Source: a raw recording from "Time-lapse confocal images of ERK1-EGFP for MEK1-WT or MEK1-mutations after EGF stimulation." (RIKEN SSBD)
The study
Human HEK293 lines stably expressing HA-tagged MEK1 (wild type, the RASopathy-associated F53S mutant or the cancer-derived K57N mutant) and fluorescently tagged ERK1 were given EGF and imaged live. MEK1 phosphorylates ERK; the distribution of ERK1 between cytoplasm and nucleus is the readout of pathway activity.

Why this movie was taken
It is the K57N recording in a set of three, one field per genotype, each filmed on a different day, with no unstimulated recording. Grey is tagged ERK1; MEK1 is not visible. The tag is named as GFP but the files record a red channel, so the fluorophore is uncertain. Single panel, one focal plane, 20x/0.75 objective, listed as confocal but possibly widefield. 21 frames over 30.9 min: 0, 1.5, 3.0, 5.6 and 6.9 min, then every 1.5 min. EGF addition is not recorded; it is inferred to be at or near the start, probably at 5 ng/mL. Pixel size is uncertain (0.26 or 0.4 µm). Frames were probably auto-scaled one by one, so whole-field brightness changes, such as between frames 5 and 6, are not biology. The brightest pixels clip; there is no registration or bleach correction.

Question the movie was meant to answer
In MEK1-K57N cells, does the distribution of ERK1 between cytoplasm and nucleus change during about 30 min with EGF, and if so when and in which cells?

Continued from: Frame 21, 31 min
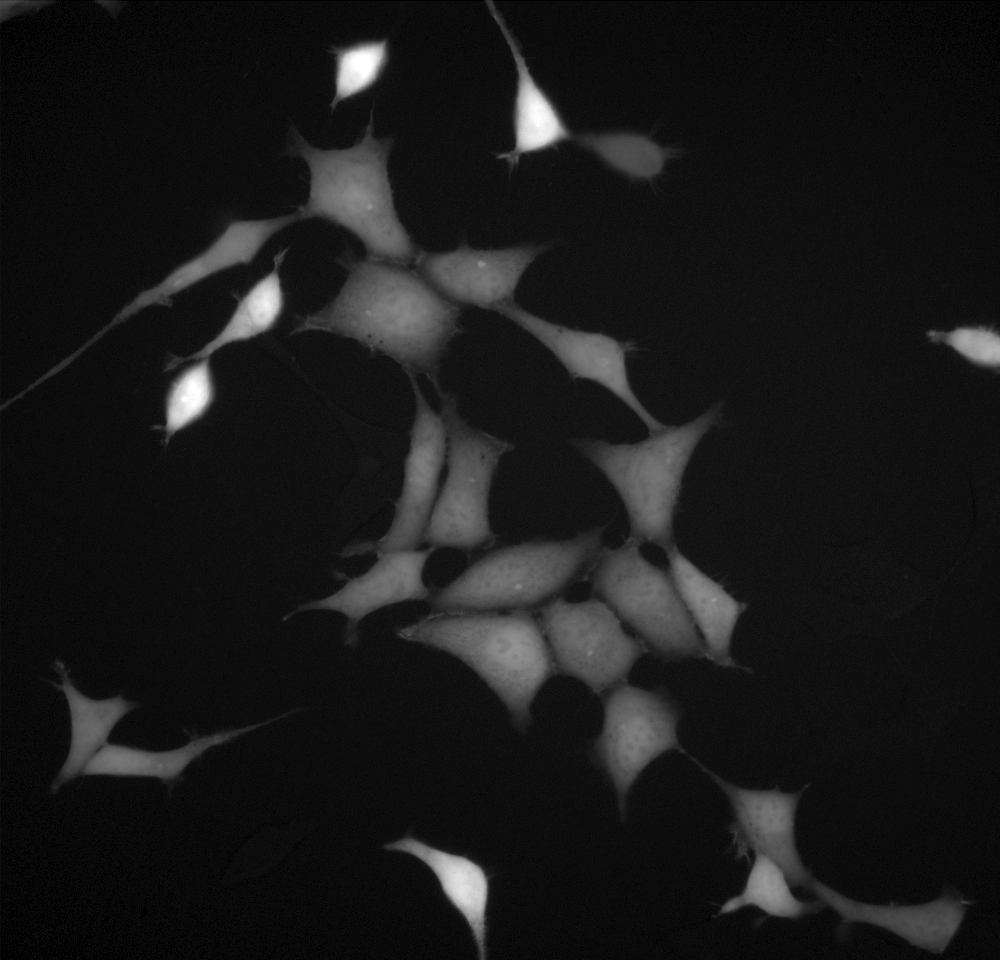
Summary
EGF receptor signalling runs through Ras, RAF and MEK1 to ERK1, whose phosphorylation loosens cytoplasmic anchoring and favours nuclear entry. In these K57N cells, ERK1 already occupied both compartments at 0 min in most cells; only the dim upper cell kept a dark, probably ERK1-excluded nucleus. Nuclei were only faintly distinct at 6.9 min, then most clustered cells enriched ERK1 there almost together by 8.4 min, by roughly 30% relative to the nearby cytoplasm, and largely held it at 9.9 min. The dim cell's dark oval filled in at the same step. The enrichment faded sharply by 11.4 min and was back to its starting level by 12.9 min. Phosphatases and negative feedback probably let export and anchoring prevail, though neither is visible. Single cells enriched nuclear ERK1 again, the pear-shaped cell at about 16 to 20 min and the upper cell of the lower-right pair at about 29 min, but no second shared pulse followed. Throughout, individual cells retracted, rounded and sometimes respread, probably through actin assembly, contractility and changing adhesion, without consistently matching ERK1 shifts.

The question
Partly answered. ERK1 distribution does change: most clustered cells show one nuclear pulse, clearest at 8.4 and 9.9 min and largely gone by 11.4 to 12.9. The two broad upper cells, most of the lower cluster and the lower-right cells show it best; the large triangular cell gains little, the lower-left pair shows no readable change, and clipping and thickness limit reading of the brightest cells. Because the shift occurs within cells, rescaling does not explain it. The companion fields differ in where they start: most wild-type and F53S cells begin with dark nuclei, which fill between about 4.5 and 7.5 min. Wild-type nuclei darken again within minutes, whereas F53S nuclei stay filled to about 18 min or longer. K57N cells therefore appear to start without the exclusion the others show, go above it briefly and return to it. One field per genotype, filmed on different days, cannot prove that K57N causes this. Attribution to EGF is likely but unproven without an unstimulated recording, and localisation does not measure ERK activity: in fibroblasts, GFP-ERK1 left the nucleus while ERK activity persisted (PMC4023404).

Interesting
1. EGF may have arrived during the longer 3.0 to 5.6 min gap. The whole field jumps within exactly that interval and in no other single step, as handling might cause, and the companion recordings show neither gap nor jump. This would put the response about 3 to 5 min after addition. Low to moderate confidence; test with logged addition, a tracer dye and vehicle controls.

2. The dimmest upper cell alone keeps a dark, nucleus-sized oval until 6.9 min and loses it with the shared pulse, much as wild-type cells do. Lost exclusion in K57N cells may therefore depend on expression: too much tagged ERK1 for its anchors, or enough MEK1-K57N to drive basal entry, which this cell may lack. Low confidence, from one cell; test by measuring nuclear ratio against ERK1 and HA-MEK1 levels, with and without MEK inhibition before EGF.

3. Small ERK1-excluding spots appear near ruffling cell edges, in the elongated right-hand cell and pear-shaped cell by 19 min, in the lower broad cell by 26 to 28 min, and in the upper cell of the lower-right pair by about 28 min. They could be macropinosomes, which EGF is known to induce in other cells (PMC9012786). Moderate confidence that they are vesicles, low for their origin; test with fluorescent dextran and PI3K or macropinocytosis inhibitors, with and without EGF.

